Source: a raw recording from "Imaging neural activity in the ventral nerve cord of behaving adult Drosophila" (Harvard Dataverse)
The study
The authors open the dorsal thorax of adult flies to record, by two-photon microscopy, from nerve cord neurons and from axons in the neck connective while the tethered fly moves its legs on an air-supported ball.

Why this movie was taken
It is one of many trials collected to assess the functional properties of the DNa01 descending neuron pair; it was not picked as an example. A split-GAL4 line (SS00731) drives GCaMP6s (cyan, calcium) and tdTomato (red, activity-independent); white is both. Left: x-z cross-section of the neck connective, 0.104 µm/px horizontally; depth is vertical, scale unknown. Spots are not individually identified, may include other axons, and the fly's left/right is unrecorded. Right: infrared side view, one snapshot per frame; yellow is a computed tint on pixels that moved during that frame. Steps and walking direction are not resolved. 325 frames, 0.727 s apart, 0-235.5 s; each is a smoothed mean of 2 scans at fixed contrast, without added motion correction. Shifts or changes shared by both colours suggest tissue motion. Behaviour video covers 0.7-235.5 s (black otherwise). Behaviour is spontaneous apart from an air puff at 88.2 s. No control group.

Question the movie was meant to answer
Does the calcium signal in these axons change over the trial, and does any change relate to the fly's movements?

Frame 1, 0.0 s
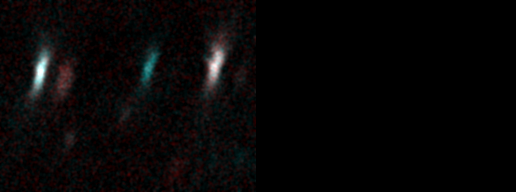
The neck connective carries the descending axons through which the brain influences the leg circuits of the ventral nerve cord, and this plane cuts across several of them. DNa01 is a bilateral pair, with cell bodies in the brain and axons running down to the nerve cord; in other work, DNa01 activity has been linked to walking and turning. When such a neuron fires, calcium enters its axon and GCaMP6s brightens, then fades over roughly a second or more, so single spikes are not resolved here. tdTomato does not respond to calcium and serves as a check against axons shifting through the plane.

At the start, two widely separated axons carry both proteins strongly and are probably the best candidates for the DNa01 pair. One has more GCaMP6s relative to tdTomato than the other, which could mean higher calcium or just unequal expression. Between them, a third axon shows mainly GCaMP6s, while a dim neighbour of the GCaMP6s-rich axon shows mainly tdTomato, so expression clearly differs between fibres. Their tall profiles are probably largely depth blur. Without a baseline or behaviour video yet, neither activity nor movement can be judged; the trial will test whether calcium changes accompany spontaneous movement or the later puff.

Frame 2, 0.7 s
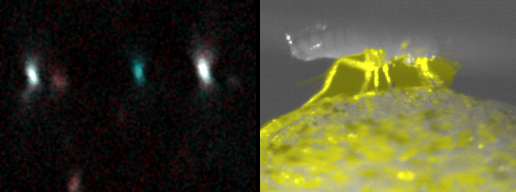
The fly is already active when the behaviour record begins: motion marks several legs and much of the ball surface, so the legs are probably turning the ball, as in walking, though steps and direction are not resolved. Its movement onset was not captured, because the video simply starts here.

The connective moves too. All the main axons shift the same way by roughly 1 µm in both GCaMP6s and tdTomato, and their lean reverses, probably because the tissue moves while each depth scan is being built. Leg and body effort likely tugs the nerve cord. The profiles are also shorter, so their earlier height was probably partly motion, not just depth blur.

The axon that had relatively more tdTomato now has a more even balance, hinting at a GCaMP6s rise, while the opposite candidate shows no such gain. With one comparison during movement, a calcium response cannot yet be claimed.

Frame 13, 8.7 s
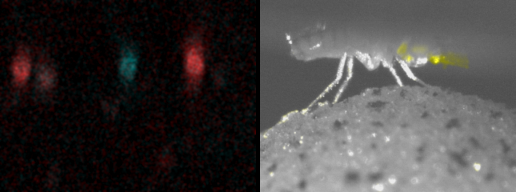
The fly has stopped walking, and calcium falls in both DNa01 candidates. Ball motion, strong through 2.2 s, has nearly ended by 3.6 s, when GCaMP6s is still high in both axons. It then drops progressively until tdTomato dominates by 7.3 s. Because tdTomato persists, tissue shift alone cannot explain this loss. The lag is probably the slow clearance of calcium and of the indicator's signal after firing drops. Both candidates were therefore probably already elevated at 0.7 s, including the one that showed no gain then.

The middle axon keeps its GCaMP6s until a modest dimming at 8.7 s, when all profiles shift and broaden, so that may be motion.

From about 7.3 s the front legs lift and sweep ahead of the body while the ball stays nearly still, probably grooming. The candidates stay low, suggesting they do not follow every leg movement. One walking bout cannot establish the link.

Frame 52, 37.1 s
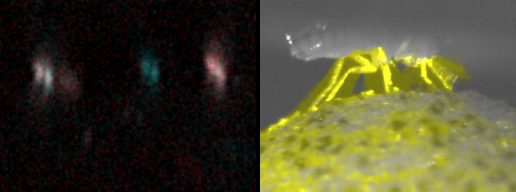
Calcium rises again in both DNa01 candidates as the fly resumes walking, but the two axons do not rise together, and the lead passes back and forth. The far axon gains GCaMP6s first, at 12.4-13.8 s, while its partner beside the dim neighbour is still mostly tdTomato. The partner then catches up and overtakes it by 15.3 s. In the next bout the far axon leads again at 23.3 s, and the partner is ahead by 24.7 s. By 30-32 s the partner is strongly GCaMP6s-rich, and it keeps the higher ratio at 37.1 s. Fixed expression differences cannot explain these reversals, so the two neurons are probably driven partly independently. Other work links side-to-side differences in DNa01 firing to steering (PMC12279373), so changes in turn direction could be the cause, but direction is not resolved here.

Between these bouts the fly stands still from 17.4 to 20.4 s. Both axons keep moderate GCaMP6s at 18.2 s but decay steadily to a low level, as expected of residual calcium. A short halt at 35.6-36.4 s also lowers both without returning them to rest.

The middle axon shows no comparable rise. The paired copies of every axon at 27.6 and 32.0 s are tissue displacement between averaged scans, not extra axons.

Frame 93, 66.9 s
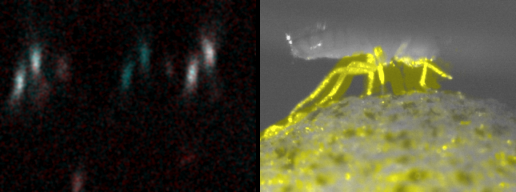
Calcium in both DNa01 candidates falls during a pause and returns with walking, repeating the earlier cycle. While the fly walks, the partner beside the dim neighbour is well ahead at 39.3 s, but the far axon has caught up by 41.4 s and both are rich in GCaMP6s at 42.2 s. When the fly stands nearly motionless at 47.2 s, they keep an intermediate balance, and by 52.3 s, still standing, both are dominated by tdTomato. This supports reading the signal at 18.2 s as residual calcium. Grooming is not needed for the low state, since here the legs are simply planted.

When walking resumes, both axons begin to rise together by 53.8 s and then differ: at 56.7 s the far axon is strongly GCaMP6s-rich while its partner has only partly recovered. By 61.8 s the partner has the higher ratio, and at 66.9 s both are elevated. A shared walking drive plus changing side-specific drive, perhaps related to turning, would fit, but direction is unresolved.

The middle axon keeps most of its GCaMP6s through the pause and dims mainly when motion spreads or splits its profile, so it shows no clear walking-linked rise.

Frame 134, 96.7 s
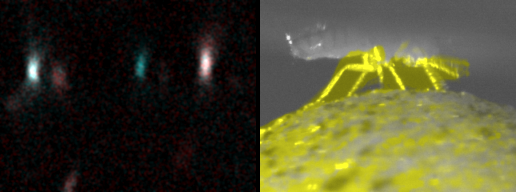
Both DNa01 candidates go through two more cycles of low calcium at rest and higher calcium with walking, the second after the air puff. By 72.0 s walking has stopped and tdTomato dominates both axons, although the front legs are sweeping ahead of the body, as in the earlier probable grooming. GCaMP6s partly recovers in both during walking at 77.0 s, then is low again while the fly stands at 81.4 and 86.5 s, just before the puff.

The puff at 88.2 s brings only small leg shifts at first, with both axons still low at 88.7 s; vigorous walking starts near 90.1 s. The axon beside the dim neighbour rises with it and is GCaMP6s-rich by 91.6 s, when the far axon has barely begun. The far axon follows about 2-3 s later, briefly passes its partner at 93.8 s, and is tdTomato-tinged again by 96.7 s. The puff probably provoked this walking, perhaps with a turn that changed direction. A direct sensory response cannot be separated from walking, but neither axon jumps at the puff itself, and the unprompted rise at 77.0 s shows that no puff is needed. The middle axon keeps its GCaMP6s at rest and shows no clear puff response.

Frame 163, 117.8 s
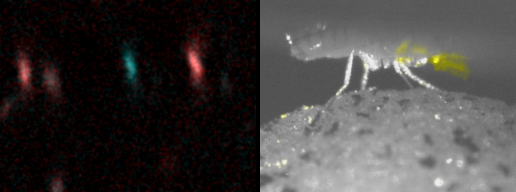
Both DNa01 candidates go through another calcium cycle: they are falling while the fly stands still at 100.3 s, rise as it walks from about 103 to 114.1 s, and are tdTomato-dominated again by 117.8 s. After each halt the GCaMP6s excess fades with a time constant of about 2 s in both axons, fitting a stop in firing followed by indicator decay. In the first pause it is still draining when walking resumes, so full rest is not reached.

The rise is staggered. The axon beside the dim neighbour is already GCaMP6s-rich at 103.9 s, while the far axon is still tdTomato-tinged; it becomes balanced at 107.6 s and GCaMP6s-rich at 110.5 s. In the bouts seen at 13.1 and 56.7 s the far axon led, so neither axon simply has a faster indicator. A side-specific drive that varies between bouts, perhaps with turning, remains the likelier explanation.

At 117.8 s the front legs sweep while the other legs stay planted, again probably grooming, and both candidates are low. The middle axon keeps its GCaMP6s in both pauses and dims slightly as its profile broadens at 110.5 s, so it still shows no walking-linked rise.

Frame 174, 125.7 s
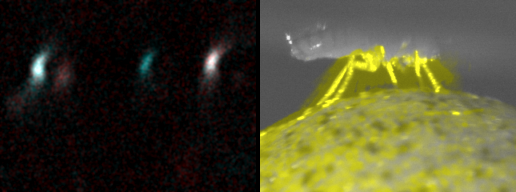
Calcium rises in both DNa01 candidates as the fly goes from probable grooming to walking, and here the start of the bout is visible. At 119.2 s the front legs are still extended ahead of the body, the ball barely moves and both axons remain low. By 120.7 s the legs and ball are moving; the axon beside the dim neighbour has begun a small GCaMP6s gain, while the far axon is still at rest.

The far axon then overtakes, reaching near balance by 122.1 s and brightening further by 124.3 s. Its partner stalls at a tdTomato-tinged level until 124.3 s, then becomes GCaMP6s-rich by 125.7 s. The far axon's delay of roughly a second after ball motion may partly reflect slow indicator rise, so it does not show that firing follows movement. The partner's plateau and late climb, in continuous walking, again suggest separate side-specific drive, perhaps a change in turning.

The dim neighbour shows little of the partner's late gain, and the middle axon shows no rise, so tissue motion is an unlikely cause.

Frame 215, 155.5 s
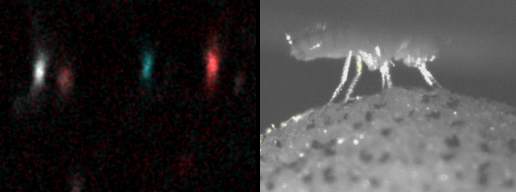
Calcium stays elevated in both DNa01 candidates through a long spell of walking, then falls unequally when the fly stops. Both are GCaMP6s-rich at 130.8 and 135.9 s. From about 138 s the far axon settles to a somewhat lower, mostly tdTomato-tinged level while its partner beside the dim neighbour stays high, so drive to the far neuron probably varies within walking, perhaps with turning. The partner's drop at 141.0 s lasts a single frame; its dip at 145.4 s follows a brief halt near 144.7 s, and it is GCaMP6s-rich again by 147-150 s.

The fly halts at 151.9 s, moves briefly at 152.7 s and stands from 154.1 s. The far axon falls throughout, but the partner rises again with the brief movement and is still balanced at 155.5 s, when the far axon is strongly dominated by tdTomato. Renewed one-sided drive during that movement, perhaps continuing as the fly stands, fits better than residual calcium from the walk alone.

The middle axon dims slightly at rest, and the dim neighbour stays tdTomato-dominated, so neither follows these changes. Doubled profiles at 135.9 and 145.4 s again reflect tissue displacement.

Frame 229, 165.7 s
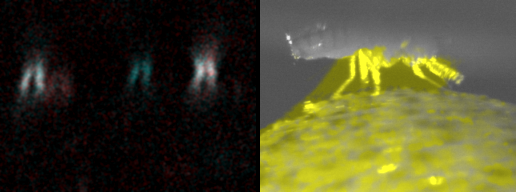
Calcium in both DNa01 candidates falls during the pause, but far more slowly in the axon beside the dim neighbour, then climbs again as walking resumes with that axon leading. While the fly stands still, this axon is only slightly tdTomato-tinged at 157.0 s and remains well above its resting level at 159.2 s. Its decay here takes about 6 s, against 2-3 s after most halts, so residual calcium alone is a poor explanation; the neuron probably kept some drive while the fly stood. The far axon reaches its floor by 157-158 s.

At 159.2 s the legs and ball start to move and the far axon is still at rest. By 160.6 s the leader is GCaMP6s-rich, while the far axon has only begun to recover, reaching balance near 162.8 s. The leader started from a higher ratio, but in the 119-125 s bout the far axon had pulled ahead, so side-specific drive that changes between bouts, perhaps with turning, remains likely.

During the strongest ball motion, at 165.7 s, every main axon is doubled and dimmer, including the middle one, so displacement explains most of that dimming. The far axon stays near balance and the leader's GCaMP6s excess shrinks, possibly a small calcium fall. The middle axon and dim neighbour show no walking-linked rise.

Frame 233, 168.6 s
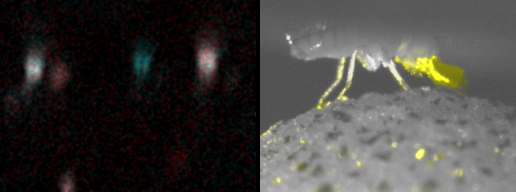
Calcium in both DNa01 candidates starts to fall as the fly slows to a halt, and the far axon drops first. Ball motion weakens from 166.4 s and has nearly stopped by 168.6 s, when the front legs sweep ahead of the body while the other visible legs stay planted, probably grooming again.

The far axon is near balance and bright at 166.4 s, then tdTomato-tinged from 167.2 s, with legs and ball still moving. Its partner beside the dim neighbour is GCaMP6s-rich at 167.2 s and only reaches balance at 168.6 s. The far axon started from a lower ratio, so a shared loss of drive could look staggered; separate drive, perhaps with a turn while slowing, is also possible. The partner's renewed GCaMP6s excess means any fall at 165.7 s was brief at most.

The middle axon keeps its GCaMP6s, dimming mainly when displacement doubles every main profile at 167.9 s.

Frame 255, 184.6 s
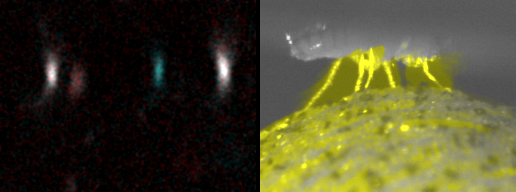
Calcium in both DNa01 candidates finishes falling while the fly probably grooms, stays low for at least 5 s, then climbs again as walking resumes. By 171.5 s tdTomato dominates both axons. They remain low while the front legs sweep at 173.7 s and while those legs are held out almost motionless at 176.6 s. This is the clearest evidence so far that these neurons do not follow front-leg movement as such.

The fly lowers its front legs and takes a short spell of walking at 178.1-178.8 s, turning the ball. The far axon responds first, with a slight GCaMP6s gain by 178.8 s; the partner follows weakly by 179.5 s as the ball slows. The fly then pauses at 180.3 s and sets off again by 181.0 s. In this longer bout the axon beside the dim neighbour reaches balance first, by 181.7 s, and the far axon, which had stalled, catches up by 184.6 s, when both are bright. The leading side thus switches within about 3 s, again fitting shared walking drive plus side-specific input.

The middle axon and dim neighbour show no comparable rise, which argues against tissue motion as the cause.

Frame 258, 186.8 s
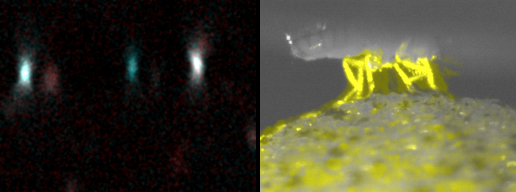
Calcium climbs further in the DNa01 candidate beside the dim neighbour, while the far axon holds its elevated level as the fly keeps walking. The first axon goes from a near-even balance at 184.6 s to clearly GCaMP6s-rich by 185.3 s, and stays so through 186.8 s. The far axon keeps a near-even balance throughout, so this neuron pair again diverges within a single bout. Extra drive to one side is the likely cause, perhaps with a turn, though direction is unresolved.

The legs move throughout. By 186.8 s they are bent close under the body and motion covers less of the upper ball, so the fly may be slowing or changing its stepping. The calcium gain precedes this, but one instance cannot link them.

All the axons shift sideways together, and the main profiles bend or split at 186.1 s, as expected of connective movement. The dim neighbour stays tdTomato-dominated and the middle axon shows no sustained gain, so displacement does not explain the one-sided rise.

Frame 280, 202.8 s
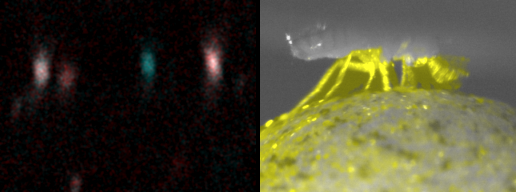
Calcium in both DNa01 candidates follows two pauses and the walking after each, with the two axons remaining unequal. The fly halts briefly at 187.6-188.3 s and GCaMP6s falls in both, further in the far axon, which is clearly tdTomato-tinged at 189.0-189.7 s as walking restarts. Its partner beside the dim neighbour is GCaMP6s-rich again by 189.7 s, whereas the far axon regains balance only by 193-194 s. The dip therefore fits the halt, and the slower recovery on one side again suggests side-specific drive, perhaps with turning.

The far axon already starts to fall while walking ends, at 195-196 s. By 197.7 s the fly stands with its legs planted. The far axon is then dominated by tdTomato, but its partner is still balanced and becomes tdTomato-tinged by 199.9 s. The partner entered the pause with the higher ratio, so residual calcium could explain this lag without later firing.

At 202.8 s the legs and ball move again and both axons regain some GCaMP6s, more clearly the partner, though it also started higher. This is probably an early, incomplete rise. The middle axon keeps its GCaMP6s throughout the pause and shows no walking-linked gain.

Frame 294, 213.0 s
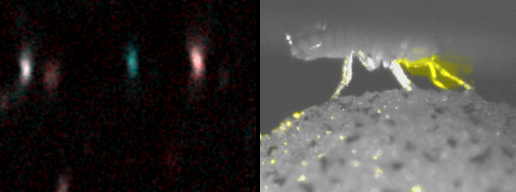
Calcium in both DNa01 candidates completes its rise as the fly walks, then starts to fall as walking gives way to probable grooming. The axon beside the dim neighbour leads, becoming GCaMP6s-rich by 204.2 s while the far axon only nears balance. By 206.4 s the two are similarly balanced, because the leader's ratio has dipped a little while the far axon keeps climbing. The leader is GCaMP6s-rich again from 207.9 s through 211.5 s, another divergence within walking that may reflect turning.

At 211.5 s ball motion is already weak, yet both axons remain bright, consistent with slow indicator decay or drive that has only just ended. By 213.0 s the front legs sweep ahead of the body over a nearly still ball. The far axon is tdTomato-tinged, but its partner, which started higher, has only returned to balance, as in earlier stops.

The middle axon keeps its GCaMP6s after the halt, and the dim neighbour stays tdTomato-dominated; the split profiles at 207.9 s reflect displacement.

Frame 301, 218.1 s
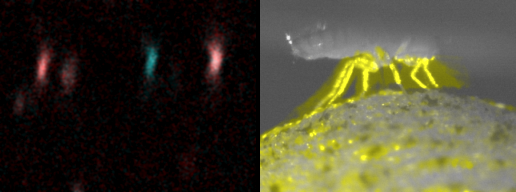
Calcium in both DNa01 candidates finishes falling while the fly probably grooms, then just begins to recover as walking restarts. The axon beside the dim neighbour loses its remaining GCaMP6s excess by 213.7 s, and both are dominated by tdTomato from 215.1 to 216.6 s, while the front legs sweep and then stay raised over a nearly still ball.

At 216.6 s the planted legs start to shift, yet both axons are near their lowest. Strong leg and ball motion follows at 217.3 s, with only a slight GCaMP6s gain, clearer by 218.1 s in the far axon; its partner still lags. Visible movement precedes the rise, but slow indicator kinetics could hide earlier firing. The far-axon lead is small, but opposite to the previous bout's, and again fits varying side-specific drive.

While the front legs are raised all main axons sit 1 to 1.5 µm to one side, as in earlier grooming, and they swing back by roughly 2 µm between 216.6 and 218.1 s as walking begins, probably from the change in posture and effort. The middle axon keeps its GCaMP6s without a matching rise, so displacement alone is an unlikely explanation for the far axon's gain.

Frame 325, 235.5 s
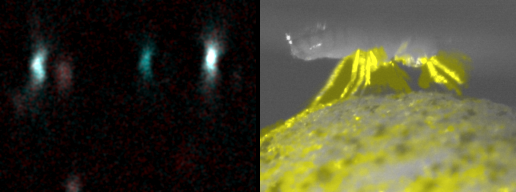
Calcium in the two DNa01 candidates diverges sharply as the fly walks, and both end the trial elevated. The axon beside the dim neighbour is GCaMP6s-rich by 219.6 s and more so at 223.9 s, while the far axon stays tdTomato-dominated despite vigorous leg and ball motion. The far axon reaches balance only at 226.8 s, as its partner's excess shrinks, and is GCaMP6s-rich by 227.6 s. Its slight head start at 218.1 s was not a lasting lead.

A lag of about 9 s is too long for indicator rise alone, so the far neuron probably received little drive early in this bout, perhaps because the fly was turning; direction remains unresolved. For once the dim neighbour changes too: its GCaMP6s climbs by roughly half relative to tdTomato, peaks at 225-227 s, and fades by about 233 s. Light from the bright axon beside it is an unlikely source, because that axon was as bright in earlier bouts without this change. The middle axon shows no matching rise, and displacement explains the forked profiles at 221.0 s.

Across the trial, calcium in both candidates repeatedly rises with walking and falls during rest or probable grooming, with changing side-to-side differences. This is correlation in one fly; it does not show that these neurons cause walking.

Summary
DNa01 descending neurons carry brain commands through the neck to leg circuits in the nerve cord. Firing lets calcium into the axon and raises GCaMP6s relative to tdTomato. Two widely separated axons, probably the DNa01 pair, went through repeated calcium cycles. Both were elevated in early walking and tdTomato-dominated by 7.3 s, after the fly stopped. Calcium rose again with later walking bouts (for example 53.8-66.9, 103.2-114.1 and 120.7-125.7 s). It fell when the fly stood still (52.3, 86.5 s) or swept its front legs, probably grooming (72.0, 117.8, 173.7 s), usually with a time constant of 2-3 s. Vigorous walking began about 2 s after the 88.2 s puff; the axon beside the dim neighbour rose with it and the far axon followed 2-3 s later. The two axons often diverged, most sharply at 219.6-225 s, and both ended elevated at 235.5 s. A shared walking-related drive plus changing side-specific drive would explain this. The middle axon showed no comparable cycle; the dim neighbour rose only once, at about 220-230 s. Body movement displaced all the axons.

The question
Partly answered. Calcium clearly changes: the far axon is tdTomato-dominated at rest (155.5 s) but GCaMP6s-rich while walking (235.5 s), at similar positions, so displacement alone cannot explain it. In long rests both axons settle to the same GCaMP6s-to-tdTomato ratio, about a fifth of their walking level, and this ratio follows ball motion with a lag of about 1 s. The relation is still loose: starts could lag (far axon at 90.1 s, both at 217.3 s), signal outlasted stops, one axon stayed raised through a 5 s pause (154-159 s), and one could stay low during vigorous walking (223.9 s). Front-leg sweeping alone did not raise them. The movie cannot resolve turning, spike timing or causation, nor separate puff from walking responses. Axon identity is probable, and this is one fly.

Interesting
1. The leading axon changes between and within bouts: the far axon at 12.4, 23.3 and 56.7 s, its partner at 91, 160.6 and 221.0 s. In other work the right-left difference in DNa01 firing predicts steering (PMC12279373), so this could reflect turning or bilateral competition. I am confident of the divergence, unsure of the cause. Test: record the pair with ball rotation measured, then silence one side.

2. Both axons stay low during probable grooming (173.7-176.6 s), no higher than in quiet standing. DNa01 may be recruited for locomotion, not front-leg movement, or be suppressed during grooming; DNa01 can hyperpolarize when a fly stops (PMC12279373). I am confident of the low signal, less so of the behaviour. Test: trigger grooming with dust or optogenetics; record voltage to detect inhibition.

3. The middle axon keeps its GCaMP6s, with little tdTomato, through walking and rest (155.5, 235.5 s), drifting slowly by about a fifth without following ball motion. It could be tonically active, silent with high expression, or tuned to something untested. I am fairly sure it lacks a walking-linked rise, though displacement could hide small changes. Test: trace it to its cell body, then record it during varied stimuli with motion correction.

